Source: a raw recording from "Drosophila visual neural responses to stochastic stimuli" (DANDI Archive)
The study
The authors image neurons of the motion-detection circuit in the optic lobe of living fruit flies viewing visual stimuli. They alter ion channel expression in single cell types to ask how the timing of excitatory and inhibitory inputs to the direction-selective T4 and T5 cells sets speed tuning.

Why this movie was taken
It is one of many recordings, from a control female with no manipulation listed (Mi1_ArcLD); other flies express the sodium channel NaChBac in Mi1. Mi1 neurons, excitatory medulla inputs to T4, carry the voltage indicator ArcLight, which dims slightly on depolarisation. One grey panel shows two-photon fluorescence (930 nm). The clip runs 0-59.69 s in 195 frames, each averaging 4 raw frames (about 0.31 s), assuming the stated 13 Hz; the series header says 3 Hz, taken to be an error. It is an excerpt (raw frames 5853-6632 of 8498). Stored frames appear already motion-corrected, which can leave black margins or jumps; no bleaching correction was added. Contrast is fixed, with 1 px smoothing and 2x enlargement. Scale, orientation and the stimulus during the clip are not recorded. Voltage signals may be too small to see; horizontal stripes or uniform flicker are probably stray stimulus light. The clip was not chosen for its content and may be uneventful.

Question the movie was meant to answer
How does the membrane voltage of unmanipulated Mi1 neurons vary over time during visual stimulation, and is any fluorescence change visible here?

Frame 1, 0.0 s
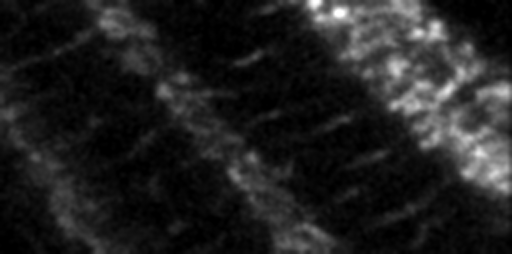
The system is a row of Mi1 neurons in the fly medulla, one per visual column, which relay brightness increments to the motion circuit. From other work, photoreceptors inhibit L1 in light, L1 then releases less glutamate, and Mi1 depolarises. The sign change uses glutamate-gated chloride channels but is shared across several synapses, with GABA also contributing [PMC6845231]. Mi1's acetylcholine release in layer M10 excites T4 dendrites, where timing relative to other inputs shapes speed tuning. This control female gives the normal Mi1 voltage signal against which NaChBac-expressing flies can be compared.

ArcLight marks Mi1 membrane, so the three parallel bands are probably the three layers where Mi1 arborises, M1, M5 and M9-10, with the middle one M5. Orientation is unrecorded, so I cannot say which outer band is M1. Thin axons run between the bands at fairly regular spacing, as expected of columnar cells. Most appear as fragments where they leave the focal plane, but one already spans the gap between M5 and the dimmer outer band. In the close-up, membrane-rich processes surround dark pockets, presumably unlabelled neighbours.

The cells look intact, but absolute brightness reflects the amount of membrane and indicator, so this frame cannot reveal their voltage. Depolarisation would appear as slight dimming, and 0.31 s averaging would blunt fast responses.

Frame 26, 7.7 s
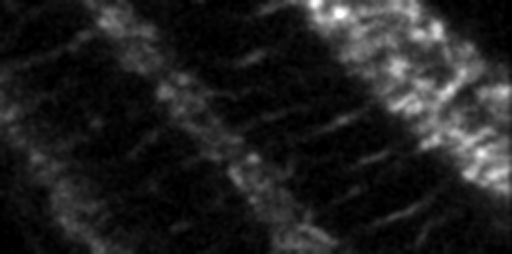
The Mi1 neurons show no visible voltage response over these 7.7 s: each layer's average stays within about 2-3%, and the same membrane-rich processes persist in the brightest layer. That does not mean the cells are silent. In other work, Mi1 signals are graded, and ArcLight probably reports them here as changes of only a few percent. If a stochastic stimulus was playing, neighbouring columns would probably also depolarise and hyperpolarise at different moments, and brief excursions would partly cancel within each 0.31 s average.

What does repeat is a brief sharpening of the arbors, at about 1.5, 3.4, 5.8 and 7.4 s, or roughly every 2 s. Layer brightness does not follow it, so it is probably rhythmic brain movement, perhaps from circulation or muscle, rather than voltage. At this frame interval a faster pulse could also appear slowed to this rate. The same movement explains why some neurites between the middle and brightest layers show longer stretches at some moments and shorter ones at others, since axons would not regrow in a second. It supports reading the fragments as parts of continuous columnar axons.

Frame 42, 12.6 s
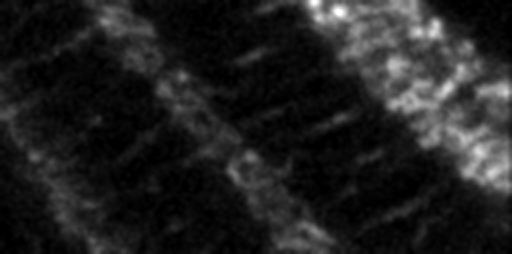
The Mi1 neurons show no change that can be read as voltage, although one stretch of the brightest layer fades slightly. Around the oblique process beside the dark pocket, membrane signal is about 5-8% lower at 9-12 s than earlier, while the neighbouring stretch of the same layer rises by about 2%. Depolarisation would dim ArcLight, but outlines change too: processes that look like separate bars at first look more like a loop around a dark pocket from about 10 s. Arbors are unlikely to remodel this fast, so a slight change of depth or tilt is likelier.

The middle layer, probably M5, is made of repeated clumps, likely the arbors of successive columns. In one clump, Mi1 membrane intermittently forms a clear ring around an unlabelled core, most sharply at 11.7 and 12.6 s. The core could be a partner neurite. L1 is one candidate, since other work shows it terminating in M1 and M5 and synapsing onto Mi1, but nothing here identifies it.

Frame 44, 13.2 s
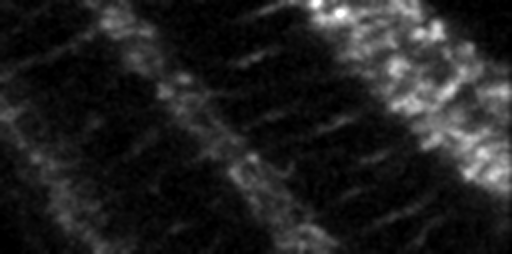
The Mi1 neurons show no resolvable voltage change over this 0.6 s; what alters is which part of each arbor lies in focus. In the probable M5 layer, the membrane ring seen at 12.6 s opens by 13.2 s into two roughly parallel strands with a dimmer gap between them. Mi1 processes may therefore flank an elongated unlabelled neurite, cut at a slightly different depth, though two separate branches could look the same. Beside this clump, a fine hooked twig becomes clearer, probably a short side branch of an Mi1 axon.

Graded depolarisation should spread through such a small neuron and dim its axon and arbors together, by only a few percent. Instead, some axon stretches sharpen while others fade, and the bright processes in the outer layer keep their positions and brighten or soften only within flicker. That pattern again favours slight brain movement over a voltage signal.

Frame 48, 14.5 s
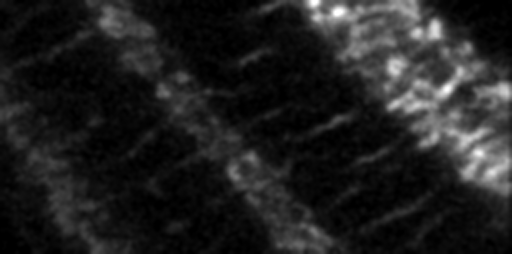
The Mi1 neurons again show no resolvable voltage change; the same arbors pass in and out of focus. In the probable M5 layer, the membrane ring that had opened into two strands at 13.2 s is partly closed at 13.5 s, loosens, and is closed again by 14.5 s, while the hooked twig beside it fades. This back-and-forth within about a second fits small reversible brain movements, not remodelling of the arbor.

In the brightest layer, Mi1 processes sharpen while the unlabelled pocket between them looks darker at 14.2 and 14.5 s. Hyperpolarisation would brighten ArcLight membrane but should not darken a neighbouring gap, so better focus explains this more simply.

Axon stretches on both sides of M5 also become easier to trace, including one between M5 and the dimmer outer band. This supports Mi1 axons running through M5 to link all three layers, though no single axon can be followed the whole way.

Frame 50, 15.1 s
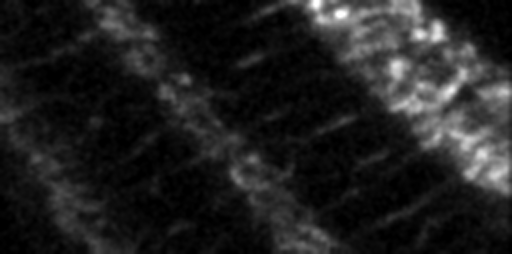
The Mi1 neurons still give no change that can be read as voltage. In the brightest layer, the oblique process beside the dark pocket is softer at 15.1 s than at 14.8 s, but its total membrane signal is slightly higher, not lower. Depolarisation would dim ArcLight, so this softening is not a depolarisation signal. Its neighbours blur and change outline with it, while the axon stretch nearest the top of the field lengthens and another beside M5 fades. M5 as a whole also becomes about 4% dimmer than a second or two earlier, just after the largest shift of the tissue so far at 14.5 s. Movement, partly smeared within the average, explains this mix better than voltage, though it could hide a few-percent signal.

In the probable M5 layer, the membrane ring loosens again into a crescent and a separate spot. A clump further along M5 now shows a faint dark centre too, hinting that Mi1 arbors surround unlabelled cores in more than one column, but it is close to the noise.

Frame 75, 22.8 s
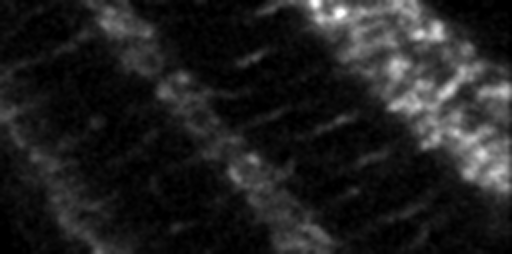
One column of Mi1 membrane slowly loses ArcLight signal over these 7.7 s. Its arbor in the probable M5 layer falls from about 9% below its starting level to about 26% below, the axon leading from it toward the dimmer outer band fades with it, and the patch of that band which the axon approaches drops by about 12%. Other axons and M5 clumps do not follow, so general bleaching or a shift of the whole plane is unlikely. The arbor keeps its fine outline, so the membrane itself seems to be dimming in place.

Dimming is the direction of depolarisation, but the change is strange as a light response. In cultured cells ArcLight loses 30-40% for a 100 mV depolarisation [PMC4242678] and responds within tens of milliseconds [PMC3842285], so this fall would need an unusually large, very slow one. Acidification inside the cell is another possibility, since the indicator's fluorophore is pH-sensitive; a local distortion of the tissue is a third.

The oblique process in the brightest layer behaves differently. Its total signal peaks near 16 s and is about 10-15% lower by 22.8 s, while the unlabelled pocket beside it becomes less sharply bounded, so depth change probably contributes there.

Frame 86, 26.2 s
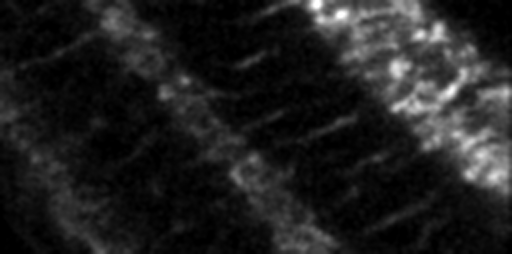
The dimming Mi1 column continues to lose ArcLight signal: its probable M5 arbor is now about 30% below its starting level, its axon has lost about a third, and the matching patch of the dimmer outer band is about 20% down. That patch looks more diffuse at 26.2 s than at 22.8 s, which fits weaker membrane against unchanged surroundings. A nearby axon spanning the same gap keeps its brightness. A global tilt is therefore less likely than something confined to this column, whether depolarisation, a pH change or local distortion.

Elsewhere the Mi1 arbors mainly change in sharpness, together and reversibly, and give no voltage signal that can be resolved. In the brightest layer, processes are crisp at 24.0 s, softer from 24.6 to 25.5 s and crisp again at 26.2 s, about one beat of the 2 s movement rhythm. Hyperpolarisation would brighten ArcLight membrane, but here bright edges gain contrast while gaps stay dark or deepen. Axon stretches between M5 and the brightest layer also sharpen at 24.0 and 26.2 s, again fitting continuous columnar axons.

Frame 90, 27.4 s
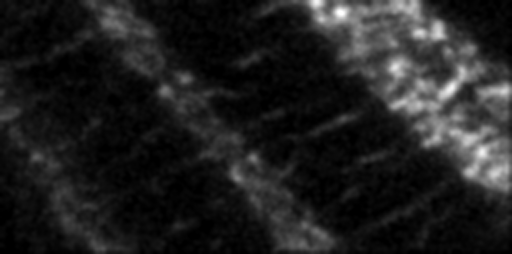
The dimming Mi1 column has levelled off over this 1.2 s, with its probable M5 arbor about 31% and its patch of the dimmer outer band about 21% below their starting levels. The axon between them is also about a third weaker. M5 arbor, axon and outer-band branches fall together, as expected if they belong to one Mi1 neuron, though overlap with a neighbour cannot be excluded.

In the brightest layer, the oblique process stays bright beside its unlabelled pocket. It and its neighbours soften together at 27.1 s and partly sharpen again at 27.4 s, which fits brief movement blur rather than voltage. In the dimmer outer band, a compact membrane-rich profile sharpens at 27.4 s. It lies outside the dimming patch and is more likely an Mi1 branch entering focus than hyperpolarisation, which should brighten the whole small neuron.

The ring in another M5 clump persists to about 27.1 s, then opens into a streak and a separate spot, while its arbor stays in place.

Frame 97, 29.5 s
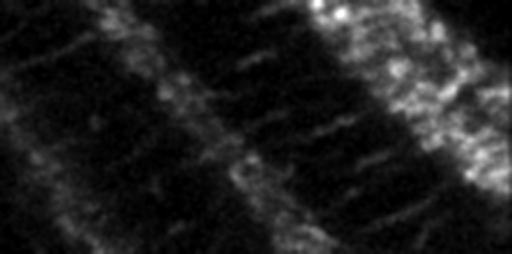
A second patch of Mi1 membrane begins to dim, this time in the brightest layer. From about 27.4 s an arbor about one column wide, lying roughly along the line of the column already affected, drops to about 12% below its starting level by 29 s. The first column's M5 arbor has meanwhile begun to recover. If both belong to one neuron, voltage alone is hard to reconcile with this order, because a depolarisation should spread through such a small cell almost at once. A slower spread, as of acidity or mechanical strain, fits better, but the two patches may also be different cells.

The plane also briefly exposes more of the columnar wiring. At 28.3 s a thin neurite can be followed obliquely through the probable M5 layer, joining the axon of the first dimming column to a shorter stretch facing the brightest layer. It is the most direct sign so far that an Mi1 axon passes through M5, though it is clear in only one frame and two overlapping branches could look alike.

The oblique process and its neighbours are crispest at 28.3 s and soften by 29.5 s, which fits the movement rhythm. The M5 ring closes at 28.0 s, opens, then closes again at 29.5 s.

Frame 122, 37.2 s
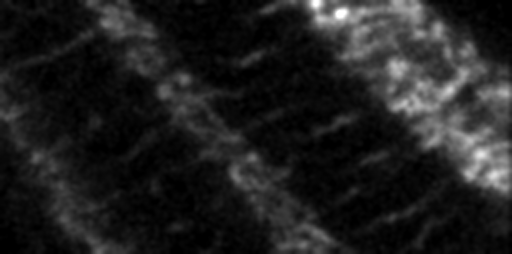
An Mi1 arbor in the brightest layer goes on dimming strongly over these 7.7 s, reaching about 32% below its starting level by 37.2 s, while the first column recovers to about 10% below in M5 and 8% below in the dimmer outer band. The arbor's brightest membranes lose about a third of their signal and its dimmest pixels only about 15%. That unevenness points to particular labelled membranes losing ArcLight signal rather than to a shadow over the whole patch. Its outline hardly changes, so loss of focus is a poor explanation, and neighbouring arbors lose only about 6%.

Depolarisation has the right sign, but a fall this large and slow would be extraordinary for a graded Mi1 response; acidification or local distortion remain possible. This loss accounts for much of a drop of about 4% in the layer's average from 29.5 s. The dimmer outer band brightens meanwhile, so uniform bleaching is not the cause.

Elsewhere the arbors keep their arrangement. The oblique process is about 10% weaker at 37.2 s than at 33.2 s. In the probable M5 layer, the membrane ring loosens after 29.5 s, while another clump resolves into two adjacent spots, clearest at 33.2 and 37.2 s, probably separate branches or cut edges of one arbor.

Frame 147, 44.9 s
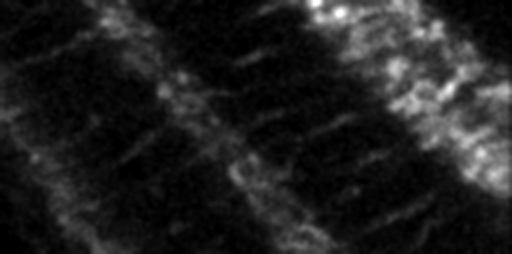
The dimmed Mi1 arbor in the brightest layer reaches its lowest point and turns around. It stays about 32-33% below its starting level from 37 to 40 s, then climbs to about 14% below by 44.9 s. The first column is essentially back to its starting brightness by about 43-45 s. Bleached indicator would not return like this, so the membrane's ArcLight signal is being reversibly changed in place, though voltage, pH and local distortion cannot be told apart. Another axon stretch between M5 and the brightest layer, with the arbor edge it reaches, is weaker from about 41 s, the axon by about 15%. This change is closer to what focus shifts produce.

Elsewhere the arbors mostly gain and lose sharpness together, still about every 2 s. The oblique process and its neighbours are crisp at 38.5 s, softer by 41.2 s, crisp at 42.5 s and softer again at 43.7 s. The probable M5 ring is also well closed at 38.5 and 42.5 s and opens at 43.7 s. A voltage change should alter membrane brightness without opening a ring, so shared brain movement remains likelier for these.

Beside the oblique process, Mi1 membrane encloses a small dim core, clearest at 42.5 and 44.9 s. Arbors here may wrap unlabelled partners too, as suggested for M5, but branches crossing in depth could look alike.

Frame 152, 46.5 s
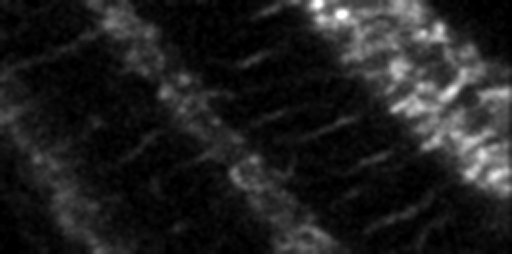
The Mi1 neurons show no fast voltage response, but a brief brain movement now has independent support. At 45.8 s the bright-layer processes, the M5 ring and several axon stretches all soften together, just as motion correction leaves a dark margin at one edge; by 46.5 s they are crisp again. Depolarisation could dim ArcLight membrane for a moment, but would not smear its outlines or shift the image. The dimmed arbor in the brightest layer instead keeps rising smoothly through this movement, to within about 10% of its starting level, so its slow change and the rapid movements are separate processes.

At 46.5 s the oblique process is longer and sharper, while the membrane around the small dim core beside it, ring-like until about 45.5 s, looks more like separate bars. This makes crossing branches a stronger alternative to a wrapped partner neurite there. The M5 ring, by contrast, closes again.

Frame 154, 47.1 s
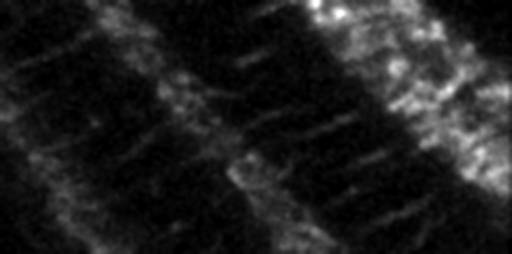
The Mi1 neurons show no resolvable fast voltage response over this 0.6 s. The oblique process in the brightest layer looks softer at 46.8 and 47.1 s than at 46.5 s, but its total membrane signal changes by only about 2%, within noise. Depolarisation would lower that total; here only the sharp edges are lost, as they are in its neighbours. The M5 ring fades at 46.8 s but has a brighter margin at 47.1 s. Changes in focus and blur explain this mix better. The slowly recovering arbor in the same layer is still about 8% below its starting brightness.

The shift exposes different parts of the columnar wiring. Thin neurites reach from the dim outer band toward M5 at 47.1 s, while the stretch that met M5 from that side at 46.5 s fades. These are probably neighbouring Mi1 axons crossing the plane at different depths. The hooked twig now looks straighter and seems to meet the ring-bearing M5 clump, supporting a side branch of that arbor, although overlap remains possible.

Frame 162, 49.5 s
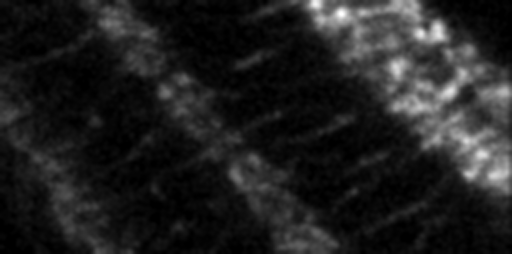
The slowly dimmed Mi1 arbor in the brightest layer completes its recovery, reaching its starting brightness by about 49 s, some 20 s after it began to fade. Such a return argues for a reversible change in the indicator's signal rather than damage or bleaching, but does not say whether voltage, pH or local distortion caused it.

No fast voltage response can be resolved. The oblique process and its neighbours soften at 48.0 s, become crisp within one frame at 48.3 s and soften again by 49.5 s. Hyperpolarisation could brighten ArcLight membrane, but here edges sharpen as the gaps between them darken, and the total signal of the oblique process is unchanged, which fits brain movement better. M5 as a whole dips by about 3-4% near 49 s, an amount that depth changes produce elsewhere.

At the sharpest moment, 48.3 s, Mi1 membrane again forms a nearly closed ring around the small dim core beside the oblique process. The separate bars at 46.5 s were therefore not lasting, and a wrapped unlabelled partner remains as plausible as crossing branches. In the probable M5 layer, a clump several columns from the familiar ring shows a rounded dim centre at 47.4 and 49.2 s, strengthening the hint that arbors there enclose unlabelled cores in more than one column.

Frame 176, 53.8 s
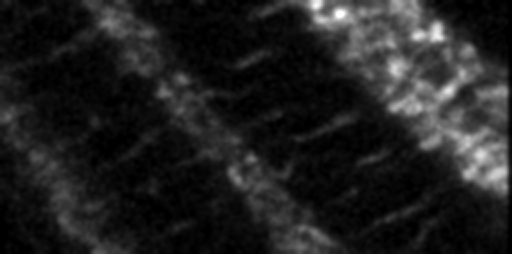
The recovered Mi1 arbor in the brightest layer slightly overshoots, reaching about 11% above its starting level near 51 s and staying about 7% above. A hyperpolarisation or a rise in pH after the dimming would brighten ArcLight in this way, but so would a small change in depth, and nothing here separates them.

No fast voltage response can be resolved. The oblique process is crisp and bright at 50.2 s, softer at 51.1-51.7 s, long and sharp at 52.3 s, then softer again. Its total signal also falls by about 13% between 50.2 and 53.8 s. Depolarisation could contribute, but should not shorten the process or blur its neighbours. A narrow dark margin left by motion correction at 53.5-53.8 s shows that the brain is still moving, so focus and blur remain the simpler explanation there.

In the probable M5 layer, the membrane ring is well closed at 51.1 and 52.3 s and less regular by 53.8 s, when the hooked twig beside it is clear. Another clump sends a fine neurite toward the brightest layer, faint at 49.5 s but visible at 51.1, 52.3 and 53.8 s. It is probably an Mi1 axon or side branch entering focus, since growth would not come and go this fast. A more distant clump again has a dim centre around 53.2 s, modestly supporting unlabelled cores in several columns.

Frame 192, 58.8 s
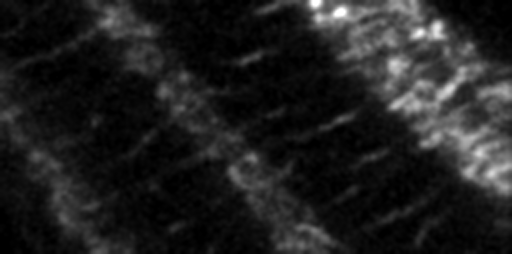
The Mi1 neurons show no resolvable fast voltage response over these 5 s. The bright-layer processes, the M5 ring and several axon stretches blur together at 54.8 s, recover by 55.4-56.3 s, soften again at 57.8 s and are crisp at 58.8 s, keeping to the roughly 2 s rhythm. Depolarisation could dim ArcLight membrane, but it should not smear outlines or open a ring, so brain movement remains the simpler cause. The two patches that dimmed and recovered earlier stay at or slightly above their starting brightness. The stretch around the oblique process declines slowly by about 3%, which could be depth, voltage or mild bleaching.

At 58.8 s, Mi1 membrane closes around an unlabelled core both in M5 and beside the oblique process. The return of both rings after so many focus shifts suggests stable arbor architecture, though crossing branches remain possible at the second. The axon spanning the gap between the dim outer band and M5 remains as clear as at the start.

The arbors look intact, without strong bleaching. Any ordinary graded response here is probably a few percent, and detecting it would require averaging over individual arbors aligned to the stimulus.

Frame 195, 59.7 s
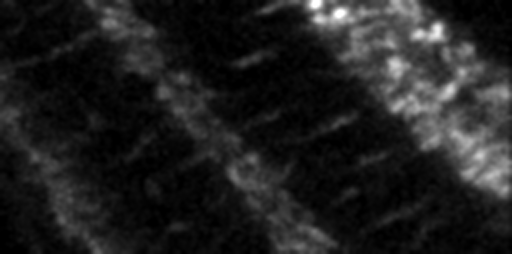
The Mi1 neurons end the clip with no resolvable fast voltage response. Over this last second the bright-layer arbors lose sharpness: the oblique process is long and crisp to 59.1 s, then shortens to its brightest stretch by 59.7 s, while its total signal changes by only about 3%. The small dim core beside it fills in from 59.4 s, and the M5 ring opens on one side. Depolarisation could dim ArcLight membrane, but should not shorten a process or fill an unlabelled gap, so a change in focus or blur is again likelier.

A short neurite near the brightest layer fades, yet the axon spanning the gap between the dim outer band and M5 stays traceable, and the patches that dimmed slowly earlier are back at or above their starting brightness. The Mi1 wiring therefore looks stable throughout, while the ArcLight signal of individual arbors did not. Whether those slow dimmings were voltage cannot be decided here. Ordinary graded responses of a few percent would probably be hidden by movement, and the stimulus timing is unknown.

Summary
Mi1 neurons carry brightness increments through the medulla to T4. In other work, L1's glutamate falls in light, Mi1 depolarises in a graded way, and its acetylcholine excites T4 dendrites; the sign change is shared across glutamatergic and GABAergic synapses [PMC6845231]. Here ArcLight marks Mi1 membrane in three bands, probably M1, M5 and M9-10, joined by columnar axons, one of which spans the gap between the dim outer band and M5 throughout.

Two things happened on different time scales. First, arbors in about one column's width dimmed slowly and recovered. An M5 arbor, its axon and a patch of the dim outer band faded together from about 14 s, reaching about 31%, a third and 21% below their starting levels near 27-29 s, and were back by about 43-45 s. An arbor in the brightest layer, roughly along the same columnar line, began at about 27 s, reached about 33% below near 39 s and recovered by 49 s. Second, sharpness rose and fell about every 2 s in all layers: the M5 ring opened and closed, and processes blurred and recovered, most tellingly at 45.8-46.5 s, when motion correction also left a dark margin. These fast changes fit brain movement.

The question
A fluorescence change is visible, but it cannot be assigned to voltage. The slow dimmings are real changes in membrane brightness: outlines persist, neighbouring arbors barely follow, and the signal returns, which argues against focus and bleaching. Depolarisation has the right sign. However, ArcLight loses 30-40% per 100 mV in cultured cells [PMC4242678] and responds within tens of milliseconds [PMC3842285], so these would be unusually large, slow depolarisations, and the lag of about 11 s between the two low points does not fit voltage spreading through one cell. Acidification or local tissue distortion are alternatives. The same search in two other control flies found no local dimming that began and recovered within the clip; a third drifted too much to judge. Fast dimmings of the oblique process, as at 15.1 and 46.8 s, were blur, since its total signal hardly fell. Ordinary stimulus-driven responses of a few percent were not resolved. That is not evidence of silence: movement, noise and 0.31 s averaging could hide them, and stimulus timing is unknown. All times rest on the assumed 13 Hz.

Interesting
1. The slow, recovering dimming of column-wide Mi1 arbors could be a large depolarisation, a pH change or a local distortion. I am confident it happened, not of its cause or that both patches are one neuron. A voltage-insensitive membrane marker in the same cells would expose distortion, and a voltage-insensitive pH sensor would expose acidification.

2. Mi1 membrane repeatedly rings an unlabelled core in one probable M5 clump (12.6, 14.5, 29.5, 58.8 s), with weaker hints in others. Mi1 may wrap a columnar partner, possibly L1. I am fairly confident of the ring but not of the partner. Two-colour imaging of Mi1 and L1, or tracing in electron microscopy, would test this.

3. The 2 s sharpening rhythm is probably a body movement reaching the brain, possibly a faster pulse made to look slow by the frame interval; another control fly shows one at about 0.8 per second. Faster imaging with the heart or muscles monitored would test this, and would show how to remove it from voltage traces.

